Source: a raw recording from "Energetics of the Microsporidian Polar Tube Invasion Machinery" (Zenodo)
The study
The authors examine the energetics of the polar tube, the invasion machinery of microsporidia. In this part they film live Anncaliia algerae spores in a polar tube firing (germination) assay, in media with 0, 0.5, 1, 2, 3 or 4% methylcellulose, which raises the viscosity.

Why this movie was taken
It is one of many single-spore recordings collected to compare polar tube behaviour across viscosities. This is spore 13 of the 0% methylcellulose control. There is one panel with one greyscale transmitted-light channel (exact contrast method uncertain) and no fluorescent marker; brightness reflects refraction and focus. There are 176 frames, 7.59 ms apart (about 132 per second), from 0 to 1.33 s. The field is 43.3 by 38.3 µm, at 0.1524 µm per pixel; no scale bar or clock is printed. Time 0 is only the clip start: the germination trigger, its timing and the temperature are unknown. The authors cropped the clip in space and time around one spore, but other spores and their tubes may be in view, and the record does not say which is spore 13. All frames are kept, with light smoothing and a fixed contrast curve that boosts faint detail near background grey.

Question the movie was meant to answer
In medium without added thickener, what do the spores and any polar tubes in view do during the clip, when and how fast?

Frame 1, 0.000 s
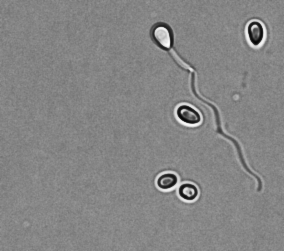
Anncaliia algerae is a microsporidian parasite whose spore works as a single-use injection device. Within its stiff wall, a coiled polar tube is anchored at the apex and packed around the infectious sporoplasm, with a posterior vacuole behind. In other work, germination is thought to raise internal pressure; the tube then shoots out, probably by turning inside out, and carries the sporoplasm to its far end, the whole sequence taking about 1.6 s in this species (PMC10468886). Here no host is present, and the control medium lacks methylcellulose, so this recording gives the low-viscosity baseline for how fast the tube extends and cargo travels.

One spore has already germinated. A wavy tube, roughly 28 µm along its visible path, leaves its narrow end and is still attached. That is short beside the 50–500 µm usually quoted for extruded microsporidian tubes (PMC10468886), so extension may be under way, although one frame cannot exclude a stalled tube or an end out of focus. The spore's pale interior and missing bright halo do not show that its contents have changed: other spores filmed in this medium look just as pale before they fire, so height relative to the focal plane could explain it. The same applies to the tube's wider, paler stretch next to the spore, which turns dark where the tube passes to another depth. The other four spores remain compact and strongly refractile with no visible tube, so they appear ungerminated.

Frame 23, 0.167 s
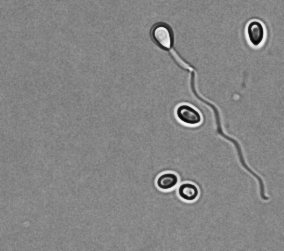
The polar tube is still lengthening, which settles the earlier question of whether it had stalled. Its distal end gains roughly 1.5 to 2 µm over 0.167 s, about 10 µm/s, and in the last frames the new tip turns sideways into a small hook. The spore and the tube nearest to it barely move while length appears at the far end, as expected if the tube turns inside out at its tip rather than sliding forward as a rod. The outermost bends also shift, so straightening may add a little to the advance.

In other work, A. algerae tubes can exceed 100 µm/s early in firing, so this one is probably in a slow late phase, with falling driving pressure or growing resistance inside the narrow tube. Growth out of the focal plane could make the speed look too low. The fired spore's pale interior and wide proximal stretch hold steady, with no sporoplasm visible at the tip. The other four spores remain unfired.

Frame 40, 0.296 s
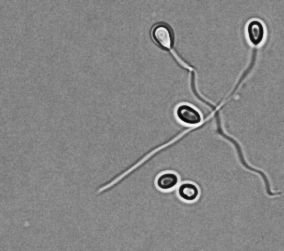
The spore above and beside the older tube has now germinated, giving the onset that the first spore's record lacked. Its polar tube breaks through the narrow apex by about 0.19 s and reaches roughly 33 µm by 0.296 s. Tip speed rises from about 50–100 µm/s at emergence to roughly 450–500 µm/s between about 0.235 and 0.274 s, then falls to 200–300 µm/s. This peak is above the 300 µm/s reported for the species elsewhere (PMC10468886). Between 0.235 and 0.251 s the racing tip veers sharply onto a new course, so a tube growing at full drive can still be redirected. The spore stays put while its stored pressure drives the tip, and the growing tube crosses the older one without stopping. The later slowing probably reflects falling pressure, longer internal flow and more drag.

A paler core opens inside this spore as the tube leaves, while two of the unfired spores darken, consistent with uncoiling or posterior-vacuole expansion. Its bright halo persists, so much of the contents probably remains. No sporoplasm has emerged.

The older tube gains about 1 to 1.5 µm, still near 10 µm/s, which supports its late-phase reading; the rest of its tip's movement is the outer tube swinging sideways. The other three spores remain unfired.

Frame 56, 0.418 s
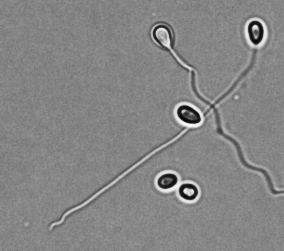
The second spore's polar tube has passed from its fast burst into deceleration, probably as driving pressure falls and resistance along the lengthening tube rises. Its tip adds about 10 µm, bringing the visible tube to roughly 43 µm, while its speed drops from about 160–200 µm/s at the start of the interval to about 60 by 0.35 s and 30–50 at the end.

The slow tip lays down small kinks that persist behind it as it advances, while the stretch formed at high speed stays nearly straight. That fits growth by eversion at the tip, and suggests that a weakly driven tip is more easily deflected or buckled. The older tube's waves may have arisen similarly. Nearer the spore, the tube shifts sideways until it overlaps the unfired neighbour, so parts already everted remain flexible.

The spore keeps its halo, but the posterior part of its pale core brightens during the interval while two of the three unfired spores darken, so its contents are probably still rearranging, for example as the posterior vacuole swells. In other work on this species, infectious material starts to enter the tube when only about half of it is out (PMC10229552), so cargo may already be inside; none has emerged. The older tube's end has left the field, so its growth can no longer be measured. The other three spores remain unfired.

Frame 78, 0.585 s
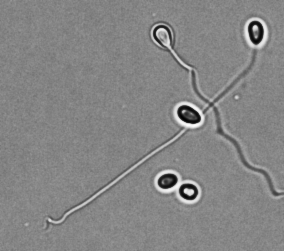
The second spore's polar tube has nearly run out of drive. Its visible path gains only about 1.5 to 2 µm in 0.167 s, roughly 10 µm/s on average and mostly before about 0.50 s, close to the late pace measured for the older tube. The new end turns sideways into a small, blurred hook and changes from bright to dark, so it is dipping out of the focal plane, and some slow growth could be hidden. A J-shaped hook at the tip is a known feature of extruded tubes in this species (PMC10468886).

The tube just behind the end still moves: its bend shifts outward by about 1 µm while the end itself hardly advances, and the tight kinks open into one smoother curve. Probably, continued weak eversion and internal pressure push and straighten the flexible wall, although the curve may also be tilting in depth.

The spore keeps its bright halo and pale core, and no sporoplasm appears, so slowing precedes any visible cargo delivery. That order is normal: in a related microsporidian, elongation is followed by a still phase while the sporoplasm passes along the tube (PMC10931468). The older tube shifts only slightly near the field edge; the other three spores remain unfired.

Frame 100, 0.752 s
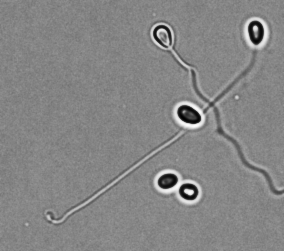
The second spore's polar tube now folds its end over in depth rather than extending visibly. From about 0.64 s a second, blurred arm appears on the opposite side of the bend while the original hook is still visible; by about 0.73 s the old arm has shortened away and the new one curls back, about 2 µm from where the hook began. Because both arms show together, the end is probably turning as a loop through depth, not simply swinging across. Residual pressure or slow eversion may be turning the soft tip, or the relaxing wall may let it rotate; growth out of the focal plane cannot be measured here. The small bright spot in the curl is more likely overlapping or tilted tube than cargo: no rounded sporoplasm swells there.

The older tube also moves, its sharp bend near the field edge opening into a smoother curve, so tubes stay flexible after fast firing ends.

The first spore's pale interior now looks separated from its narrow apex, but the unfired spores' interiors and halos change in step, so a focus shift explains this better than emptying. The three unfired spores remain ungerminated.

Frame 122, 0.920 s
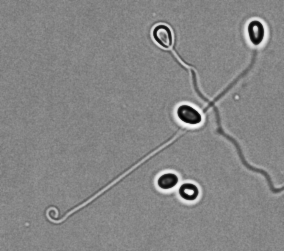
The second spore's polar tube settles its end into a flat coil. A faint, blurred loop is already traceable by about 0.77–0.82 s; its far side then sharpens until, by about 0.90 s, the whole nearly closed loop, about 2 µm across, lies in one focal plane. Most of the apparent winding is therefore a tilted, already everted end levelling out. Slow eversion may add to it, but the 1 to 2 µm gain in traceable path, about 10 µm/s at most, is an upper limit for growth. The rest of the tube hardly advances. Tube ends also hook or coil in other spores filmed in this medium, so the curl is a regular end state rather than an accident of this tube.

The bright spot seen earlier resolves into thin, overlapping tube, supporting the view that it was not cargo; no sporoplasm swells at the end. This spore still keeps its halo and pale core, so visible delivery lags tube firing by more than half a second.

The older tube's outer arm, at the field edge, swings by about 0.5 µm while its shaft holds still, so its unseen end is probably still moving. The three unfired spores remain ungerminated.

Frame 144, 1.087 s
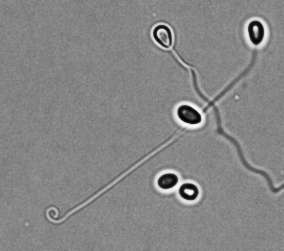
The second spore's polar tube has all but stopped: its terminal coil keeps its size, place and handedness throughout, and any further inward winding is well under 1 µm, below about 5 µm/s. The reshaping seen in the previous interval has therefore died away, either because the remaining pressure can no longer evert the tip or because a tilted end has finished settling flat. The coil neither springs open nor drifts, so the wall is probably relaxed in this curved shape or held against the glass.

This spore's halo and pale core hardly change, and no sporoplasm swells at the tube end almost 0.9 s after the tube emerged. This does not suggest failure. Other spores filmed in this medium also sit with a fully extended, still tube, and their cargo swells at the tip only about 1.1 to 1.6 s after emergence. The cargo here is probably still inside the spore or moving unseen along the tube.

The older tube's outer arm still swings slowly, by about 0.3 µm at the field edge, and the three unfired spores remain ungerminated.

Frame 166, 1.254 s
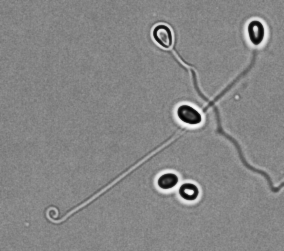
The second spore's polar tube stays arrested: its coil, shaft and path do not measurably change over 0.167 s, so any in-plane growth is below roughly 2 to 3 µm/s, against a peak near 500. With the previous interval, this makes about a third of a second without clear extension, so elongation has probably ended at a visible length of about 46 µm rather than paused briefly. The coil also holds still in this thin medium, which favours a wall set in that shape or held against the glass, though the frames cannot separate the two.

More than 1 s after the tube emerged, its spore keeps its halo and pale core and no sporoplasm swells at the tip. The tube also keeps its width, and the stretch near the spore keeps its contrast. In another spore filmed in this medium, the tube lost more than half its contrast as the sporoplasm came out, so this tube is probably still filled and in the quiet phase before delivery.

The older tube's shaft is still, but its outer arm swings by another 0.3 µm at the field edge, so its unseen end may not have settled. The three unfired spores remain ungerminated.

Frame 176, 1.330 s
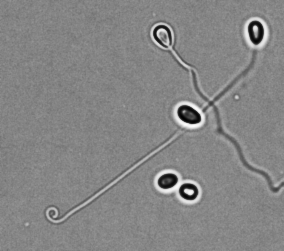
The second spore's polar tube remains arrested to the end of the clip: its coil and straight shaft keep their form for another 0.076 s, extending the period without clear growth to about 0.4 s. Stored pressure therefore drove nearly all of the extension within roughly 0.23 s of emergence at about 0.19 s, and only slow reshaping of the end followed. Either the tube is fully everted, or the remaining pressure can no longer overcome resistance; its visible length alone cannot tell these apart.

The older tube looks slightly brighter next to its spore, but the second tube's shaft and the unfired spores' halos change at the same moment, so a small focus shift is likelier than passing cargo. The second spore keeps its halo and pale core, its tube does not thin or fade, and no sporoplasm emerges at its tip by about 1.14 s after emergence. Other spores in this medium deliver about 1.1 to 1.6 s after emergence, so the clip probably stops just before delivery; failure is possible but nothing here points to it. The older tube's tip is out of view. The other three spores never germinate during the recording.

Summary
A microsporidian spore is a pressurised, single-use injector: in other work, its coiled polar tube everts and carries the sporoplasm to its tip. Five *A. algerae* spores are visible. One had germinated before the clip; its wavy tube still crept forward at about 10 µm/s until its end left the field at about 0.32 s, and its outer arm kept swinging slowly until about 1.25 s.

A second spore fired during the recording. Its tube emerged by about 0.19 s, ran at 450–500 µm/s from about 0.235 to 0.274 s, changing course on the way, and reached about 33 µm by 0.296 s. It slowed to 30–50 µm/s by 0.418 s, probably as driving pressure fell and resistance rose. Its end then hooked, folded over in depth and settled into a flat coil by about 0.90 s. From 0.920 to 1.330 s it showed no clear growth, at a visible length of about 46 µm.

The spore's body stayed put and refractile, its tube did not thin, and no sporoplasm swelled at its tip, as expected if cargo was still in transit. Three spores never germinated.

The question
The movie answers clearly for one tube and partly overall. Without methylcellulose, the second spore's tube covered about 43 of its 46 µm within roughly 0.23 s of emergence, then reshaped its end and stopped. The 0.167–0.418 s frames show firing and slowing, 0.585–0.920 s the late reshaping, and 1.087–1.330 s arrest. Speeds are in-plane estimates, so growth in depth could be missed.

The older tube shows only late creep, since its onset and final length were not recorded. Cargo delivery was not seen; the clip ends about 1.14 s after emergence, near the start of the 1.1–1.6 s range in which three other spores in this medium delivered. The trigger-to-firing delay is unknown. One firing cannot define the control population or show a viscosity effect, and which spore is number 13 remains uncertain.

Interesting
1. The second spore keeps its halo and pale core, and its tube keeps its width, for about 1.14 s after emergence. Elongation and delivery are separate phases, matching the still phase during sporoplasm passage described in a related species (PMC10931468). I am confident that no delivery is visible; that the cargo is still in transit is a likely inference. A longer recording with labelled sporoplasm nuclei would show when it moves.

2. The second tube's end makes a stable coil about 2 µm across. Other tubes in this medium also end in hooks or coils, and a J-shaped hook is known in this species (PMC10468886). Much of the visible winding was a tilted loop coming into focus. The shape is certain; whether the tip wall, the glass or weak eversion makes it is a guess. Fast volumetric imaging away from the glass could separate these.

3. The fast-formed shaft is nearly straight, whereas the slow tip formed kinks that later opened, and the older tube remains wavy. Other tubes in this medium also kink near their slow ends, so drive at the tip may influence tube shape. Confidence is low, and the older tube's fast phase was missed. Comparing local curvature with tip speed across many firings would test it.

